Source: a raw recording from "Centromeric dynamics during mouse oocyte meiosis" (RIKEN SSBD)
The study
A collection of confocal time-lapses of mouse oocytes on SUMO, PIAS ligases, Sgo2 and PP2A at centromeres, and on centromeric cohesion.

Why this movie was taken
It is one of a set of recordings of tagged SUMO2 or SUMO3 in a conjugatable (gg) or non-conjugatable (ga) form. By its folder name, this mouse oocyte in meiosis expresses SUMO3 ga, the form that should not be attached to target proteins, which can be compared with gg. Green is the tagged SUMO; magenta is not named for this set and is probably H2B-mCherry (chromosomes). White means both channels overlap in the projection, not necessarily at the same depth. Each frame is a maximum projection of 10 confocal planes 2.7 µm apart; the field is 30 µm wide (0.085 µm per pixel). There are 15 frames about 9.41 min apart, from 0 to 131.7 min. This is one of two recordings of the session, probably consecutive parts; the stage at the first frame is not recorded. No treatment is mentioned. Whole-field jumps are probably microscope re-centring. Images are smoothed, gamma 0.8, with fixed contrast per channel for this movie alone, so a weak channel can show mostly background; bleaching is uncorrected.
Question the movie was meant to answer (inferred): where is non-conjugatable SUMO3 relative to the chromosomes, and does its distribution or theirs change over the recording?

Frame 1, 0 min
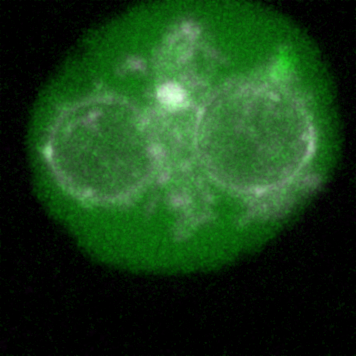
The oocyte is still in prophase I, with its nucleus closed: the rounded body nearly filling this 30 µm field, about 26 µm across, fits an intact germinal vesicle rather than the whole cell. SUMO3 ga fills the nucleoplasm and drops sharply at the nuclear boundary, so the envelope still seems to separate it from the cytoplasm, where the signal is too low to see at this contrast. Two spheres of roughly 9–10 µm are probably nucleolus-like bodies. They hold less SUMO3, and chromatin (presumed H2B) forms rims around them and strands between, resembling the surrounded-nucleolus arrangement of fully grown oocytes.

Such oocytes are normally held by cAMP and PKA until Cdk1 activates, breaking down the envelope and condensing the chromosomes. A closed nucleus cannot show whether this oocyte is still held or already released and on its way. SUMO normally forms bonds to its targets through its C-terminal di-glycine; the ga form should lack this, so what it retains should reflect nuclear partitioning or non-covalent binding.

One compact focus of about 2 µm between the nucleoli is rich in both labels. It could be a chromocentre, since SUMO gathers on pericentromeric heterochromatin in other mouse oocytes (PMC9194678), though the projection cannot prove contact. Another SUMO3 patch near the nuclear edge has little chromatin signal. SUMO3 ga is therefore not simply uniform. The recording can test whether these foci and the nuclear enrichment persist, and whether meiosis resumes.

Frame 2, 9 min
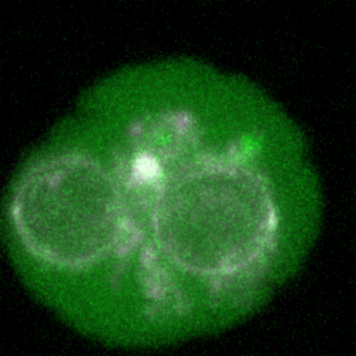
The germinal vesicle is still intact: SUMO3 ga stays confined to the nucleus and ends at its boundary, with no leak into the cytoplasm at this contrast. Envelope breakdown has therefore not begun by 9 min, although Cdk1 activation could already be under way.

The nuclear contents have turned by roughly 8°, with both nucleoli, the bright focus and the chromatin-poor SUMO3 patch largely keeping their arrangement. The envelope has moved differently. A flattened side beside one nucleolus has rounded out, leaving about 1.5–2.5 µm more nucleoplasm there, while shallow indentations mark other sides. In other fully grown mouse oocytes, actin-based stirring of the cytoplasm kicks the nucleus and makes its membrane fluctuate, while microtubules dampen the kicks (PMC9424315). That is a likely cause, although tilt within the projection could contribute.

The chromatin clumps beyond the focus now lie closer to it, but one interval cannot separate early condensation from tilt. Persistence of both SUMO3-rich sites argues for retention in nuclear structures rather than fleeting fluctuations, probably through non-covalent binding if ga cannot conjugate.

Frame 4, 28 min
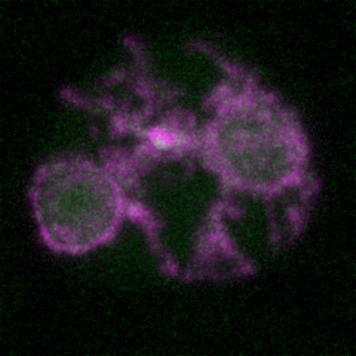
The germinal vesicle has broken down, so meiosis has resumed. At 19 min SUMO3 ga was still confined, and slightly stronger, inside a nucleus that had become more angular; a second, smaller focus rich in both labels stood out beside one nucleolus. By 28 min the nucleoplasmic pool has fallen to roughly a sixth. What is left, still above the cytoplasm, fills a faint rounded area about 25 by 23 µm, so the nuclear territory has not yet fully mixed or lost its outline. Chromatin remains in view and the surrounding cytoplasm is slightly brighter, which favours escape and dilution over bleaching or focus drift: an oocyte about 75–80 µm wide would dilute this nucleus roughly 25- to 30-fold, close to the small rise seen. Cdk1 probably disassembled the lamina and pores, though neither is labelled.

Most SUMO3 ga was therefore soluble. The chromatin-poor patch has also vanished, so its earlier persistence did not mean stable anchoring. The nucleoli, dimmer than nucleoplasm before, are now brighter than it, so they release SUMO3 more slowly. Weak signal also stays on chromatin and on one side of what is probably the same bright focus, suggesting non-covalent retention.

Chromatin now forms thick, connected strands reaching toward the former nuclear edge, consistent with early condensation. Both nucleoli have shrunk, to roughly 7–8 µm, and are probably disassembling.

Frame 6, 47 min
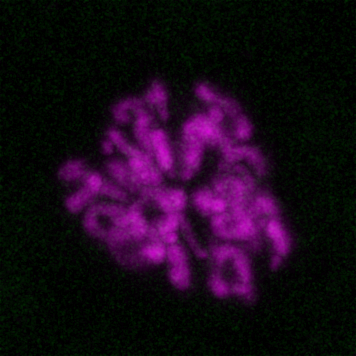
The oocyte is turning its nuclear chromatin into separate meiotic chromosomes. By 38 min both nucleolar spheres have gone and their chromatin rims have collapsed into a coarse, clumped mass about 20 by 16 µm, down from roughly 24 by 21 µm. By 47 min the clumps resolve into rods and open loops, one about 4 by 5 µm, so inward gathering came first and individualization followed. The loop resembles a ring bivalent, homologs held by crossovers toward both ends, though overlap in projection could mimic one. Condensin and Cdk1 probably drive the compaction, which would also explain the brighter presumed H2B.

The nuclear outline in SUMO3 ga has gone by 38 min, and what remains follows chromatin and the probable bright focus. This chromosomal excess falls from about 15% of the original nucleoplasmic level at 38 min to about 5% at 47 min, when it is diffuse and without foci. The retention suggested at 28 min is therefore being lost over tens of minutes rather than at once, as expected for weak non-covalent binding released as nucleoli and chromocentres are remodelled. Bleaching may contribute.

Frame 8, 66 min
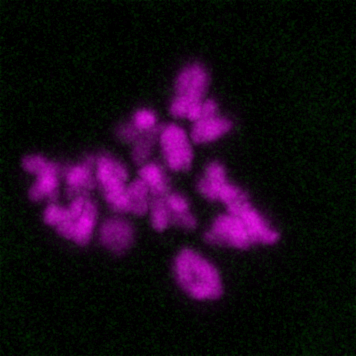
The oocyte's chromosomes have become compact, separate meiotic bodies, most of the change falling before 56 min, with further shortening and thickening by 66 min. Long strands are replaced by stout rods, crosses and V shapes, while the group stays about 20–22 µm across. Each chromosome is therefore compacting within itself, rather than the set gathering inward as it did earlier. Condensin-driven axial shortening is the likely cause.

The open loop supports the ring-bivalent reading: it stays one isolated body while its hole narrows to a faint dimple, as expected if homologs stay linked by crossovers and arm cohesion. An oval neighbour has become rounder and dimmer, probably turning or moving in depth. No plate has formed, so this is probably early prometaphase; any spindle is unlabelled.

SUMO3 ga is still measurably higher on the chromosomes than around them, by about 3% of its former nuclear level, but the excess is diffuse, still falling, and forms no centromeric foci. Completing condensation therefore does not recruit it; the chromosomes are losing the last of it, which suits weak non-covalent binding.

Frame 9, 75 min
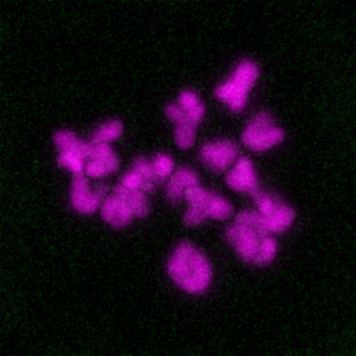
The oocyte is rearranging its chromosomes rather than compacting them further. The set still spans about 20 µm, but individual bodies have turned, changed depth and spaced themselves differently. Neighbouring bodies that touched at 66 min, at the edge opposite the probable ring bivalent, now lie about 4.5 µm apart centre to centre instead of 3.3 µm, with clear cytoplasm between them. An adjacent dim body has become a well-defined Y or cross, probably by tilting or moving in depth.

Part of the movement is shared: the group seems to have rotated by roughly 10–15°. That could be the whole oocyte or an assembling microtubule array turning; the added local separation suggests forces on individual chromosomes. In other mouse oocytes, a microtubule ball moves bivalents outward into a prometaphase belt, but this projection shows neither belt nor plate.

The probable ring bivalent keeps its compact, faintly dimpled form, consistent with homologs remaining linked. SUMO3 ga remains near background, so these movements bring no visible centromeric recruitment.

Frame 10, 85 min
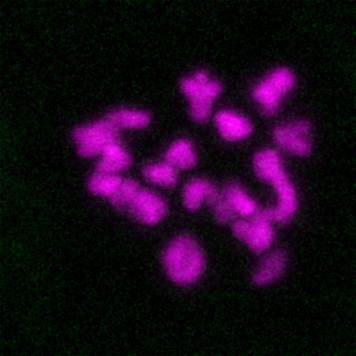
The oocyte is still in an early prometaphase-like state, and its chromosomes are being moved individually as well as turned together. The ring-bivalent candidate and the rod on the opposite edge shift in opposite directions, consistent with a further group rotation of about 10°. Other movements do not fit that turn: the Y-shaped chromosome and the oval body near it move outward by roughly 1–2 µm, and the oval body has parted from a neighbour it nearly touched, opening clear cytoplasm between them. Two bodies have also separated from the chain on the far side.

Local forces are therefore probably acting, most likely from unlabelled microtubules and motors, although depth changes could exaggerate the separations. Several bodies remain central and the group still spans about 20 µm, so no belt or plate has formed.

A curved body about 6 µm long could be a stretched bivalent or two chromosomes overlapping end to end. The ring-bivalent candidate remains compact, but its dimple is no longer clear. SUMO3 ga stays near background, with no chromosomal foci.

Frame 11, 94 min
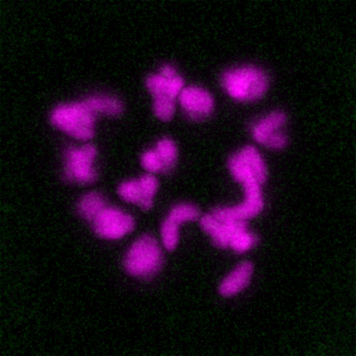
The oocyte's chromosomes are spreading from the middle of the group toward its edge, the clearest sign so far of ordered prometaphase movement. Beyond a shared drift or re-centring shift, the arch-shaped body that lay centrally moves about 2.5 µm outward, while the oval body moves about 2 µm the opposite way, up beside the Y-shaped chromosome. They leave roughly 7 µm of clear cytoplasm between them. The chain on the far side also opens into separate bodies along the rim. The whole group still spans about 20 µm, so inner chromosomes are moving out rather than the set expanding.

In other mouse oocytes, a microtubule ball pushes bivalents onto its surface at this stage, about 65–75 min after envelope breakdown, and a belt follows. That is the probable driver here, but two bodies remain inside the rim; they could lie above or below a ball, so a flat belt is unproven.

The ring-bivalent candidate stays compact. SUMO3 ga still shows no chromosomal foci.

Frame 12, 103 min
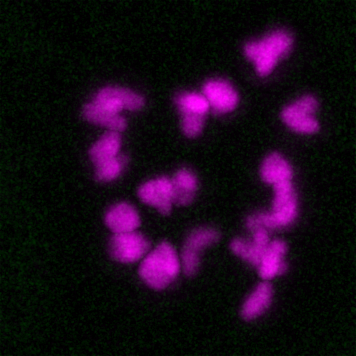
The oocyte is now spreading its chromosome set as a whole, whereas earlier the inner bodies moved out within a constant outline. After discounting a shared shift of about 2 µm, probably drift or re-centring, the group lengthens from roughly 20 to 25 µm along one axis and stays near 20 µm across. The outermost compact body moves about 3 µm outward and its V-shaped neighbour about 2 µm, while the rod and branched cluster at the opposite end move 1–2 µm the other way.

A growing microtubule ball would fit this, with motors carrying bivalents outward; tilt of the set could contribute. Movement remains individual: the Y-shaped chromosome shifts about 1 µm inward, and the two inner bodies swing from stacked to side by side. They still lie within the rim, so no complete belt has formed. The outermost body now looks three-pointed instead of rounded, probably because a bivalent has turned.

SUMO3 ga remains near background, with no chromosomal foci accompanying these movements.

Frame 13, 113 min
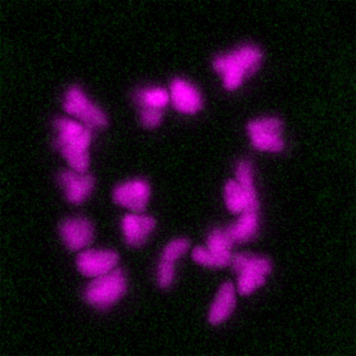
The oocyte is now distributing its bivalents around a hollow rim instead of spreading the set further. Apart from a shared shift of about 3 µm, probably drift or re-centring, the group stays near 25 by 20 µm, so the lengthening seen at 103 min has slowed. On one side, the overlapping arch and its neighbour resolve into three bodies along the rim. The compact body by the dim curved chromosome moves about 2 µm outward, opening a gap of about 2.5 µm, and the branched cluster parts into two.

The inner pair swings back from side by side to stacked, leaving a larger clear centre. This resembles a prometaphase belt seen end-on, with bivalents around an unlabelled microtubule mass, but the pair still lies inside and depth is unknown. Such reversals suit transient, lateral microtubule contacts; in other mouse oocytes stable end-on attachments form hours later. About 18–20 bodies can be told apart, close to the 20 bivalents expected if homologs remain linked.

SUMO3 ga still shows no chromosomal foci.

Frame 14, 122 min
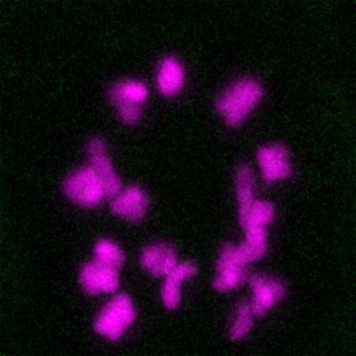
The oocyte is now clearing the centre of its chromosome group as the last inner bivalents join or approach the rim. Beyond a shared shift of about 2 µm, probably drift or re-centring, the inner pair separates from roughly 3 to 6 µm centre to centre: one body approaches the rim beside the rod, the other reaches the dim curved chromosome. This strengthens the prometaphase-belt reading, though depth remains unresolved.

The rim itself is rearranging while the set stays near 24 by 20 µm. On one side, the rod and its neighbour slide about 2–3 µm along it and bunch together, while two compact bodies move roughly 4 µm outward and somewhat apart. The opposite chain moves largely as a block, although one body now lies on the outer face of its rod. Such uneven movement suits lateral transport by unlabelled microtubules and motors better than simple rotation. Fewer distinct bodies probably reflects overlap, not lost chromosomes.

SUMO3 ga still shows no chromosomal foci.

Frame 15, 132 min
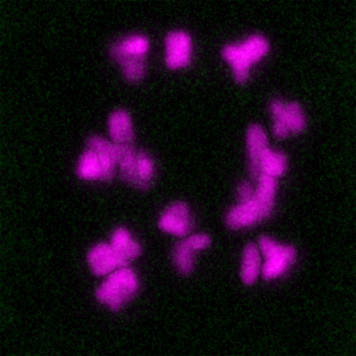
The oocyte is holding its bivalents in an open, belt-like arrangement while reorienting them locally. Apart from a shared shift of about 3 µm, probably drift or re-centring, the set stays near 24 by 20 µm and its centre stays clear. One side rises relative to the other, suggesting a slight turn or tilt, but some movements are local: in the three-body cluster one chromosome swings around its neighbour, while on the opposite side the rod moves alongside the triangular body. Transient lateral microtubule contacts remain the likely cause.

One blocky body shows three arms again, as it did at 113 min, and another now shows four, as turning bivalents held by crossovers would. The oval bivalent that left the centre stays beside the dim curved chromosome, the two still about 3 µm apart, so its arrival at the rim has lasted.

At 104–113 min after envelope breakdown, there is no metaphase plate or segregation. SUMO3 ga, once nuclear, has formed no chromosomal foci since 47 min, and its faint diffuse excess on chromosomes has now faded to under 1% of the former nuclear level. That fits a soluble, weakly bound protein, but absence of foci alone does not show defective conjugation, and bleaching and low sensitivity limit the conclusion.

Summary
A fully grown mouse oocyte waits in prophase I with its nucleus intact, then resumes meiosis when Cdk1 activates. This oocyte kept a closed nucleus at 0–19 min, with SUMO3 ga concentrated inside and chromatin (presumed H2B) around two nucleoli; whether it had already been released from arrest is not recorded. Between 19 and 28 min the envelope broke down and most SUMO3 ga dispersed, probably diluting into the much larger cytoplasm. Nucleolar spheres were gone by 38 min as chromatin gathered inward. Rods and loops resolved by 47 min, and compact bodies by 56–66 min, probably through condensin-driven shortening. One loop closed into a compact body, as expected for a ring bivalent. From 75 min chromosomes turned and moved individually, the inner ones shifted outward from about 85 min, most clearly at 94 min, and the set lengthened from about 20 to 25 µm by 103 min. By 122–132 min they surrounded an open centre, resembling the prometaphase belt that forms on the surface of a spherical spindle in other mouse oocytes (PMC12457643). The movie ended without a metaphase plate or segregation.

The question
The movie answers this largely, for one oocyte. At 0–19 min SUMO3 ga fills the nucleus, is lower in nucleoli and is enriched at chromatin-rich foci and a chromatin-poor patch. By 28 min the nucleoplasmic pool has fallen to about a sixth, faintly outlining the former nucleus, with more left in nucleoli, on chromatin and at the probable focus. The excess on chromosomes then decays from about 15% of the nuclear level at 38 min to 5% at 47, 3% at 66 and under 1% by 132 min, always diffuse after 38 min, with no centromeric foci. Two other ga oocytes behave alike. One gg oocyte of the set also loses its nuclear pool at breakdown and shows no clear centromeric foci, but keeps a diffuse chromosomal excess of about 8–13% for some 20–60 min afterwards and a bright compact body that probably derives from its nucleolus. Conjugation may therefore prolong retention rather than create foci at this stage, but one gg oocyte, separate contrast settings, bleaching and unknown expression leave this open.

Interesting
1. SUMO3 ga is strongly nuclear before breakdown, although a small tagged protein might be expected to pass through pores. The gg form is nuclear too, so conjugation is probably not the reason; active import or binding to larger nuclear partners could be. The enrichment is clear, the cause unknown. Nuclear photobleaching, tag-only controls and SIM-binding mutants would separate these.

2. Two SUMO3-rich sites behave differently: the chromatin-poor patch vanishes with the envelope, while the probable chromatin focus keeps some signal until 38 min. A chromocentre would fit the second, since SUMO gathers on pericentromeric heterochromatin in other mouse oocytes; these normally lack PML bodies (PMC9194678), so the patch needs another explanation. I am moderately sure of the difference, less of identity. Centromere, major-satellite and nuclear speckle markers, with FRAP, could test this.

3. Chromatin gathers inward before chromosomes separate, and the centre clears only later. Nuclear collapse and microtubule-driven spreading could be distinct steps. Mouse oocytes are reported not to form the tight chromosome cluster seen in human and pig oocytes (PMC10014578), so this modest contraction is worth checking. The order is fairly clear, the forces are guesses. Tubulin and actin imaging in 3D, with nocodazole or cytochalasin, would test them.

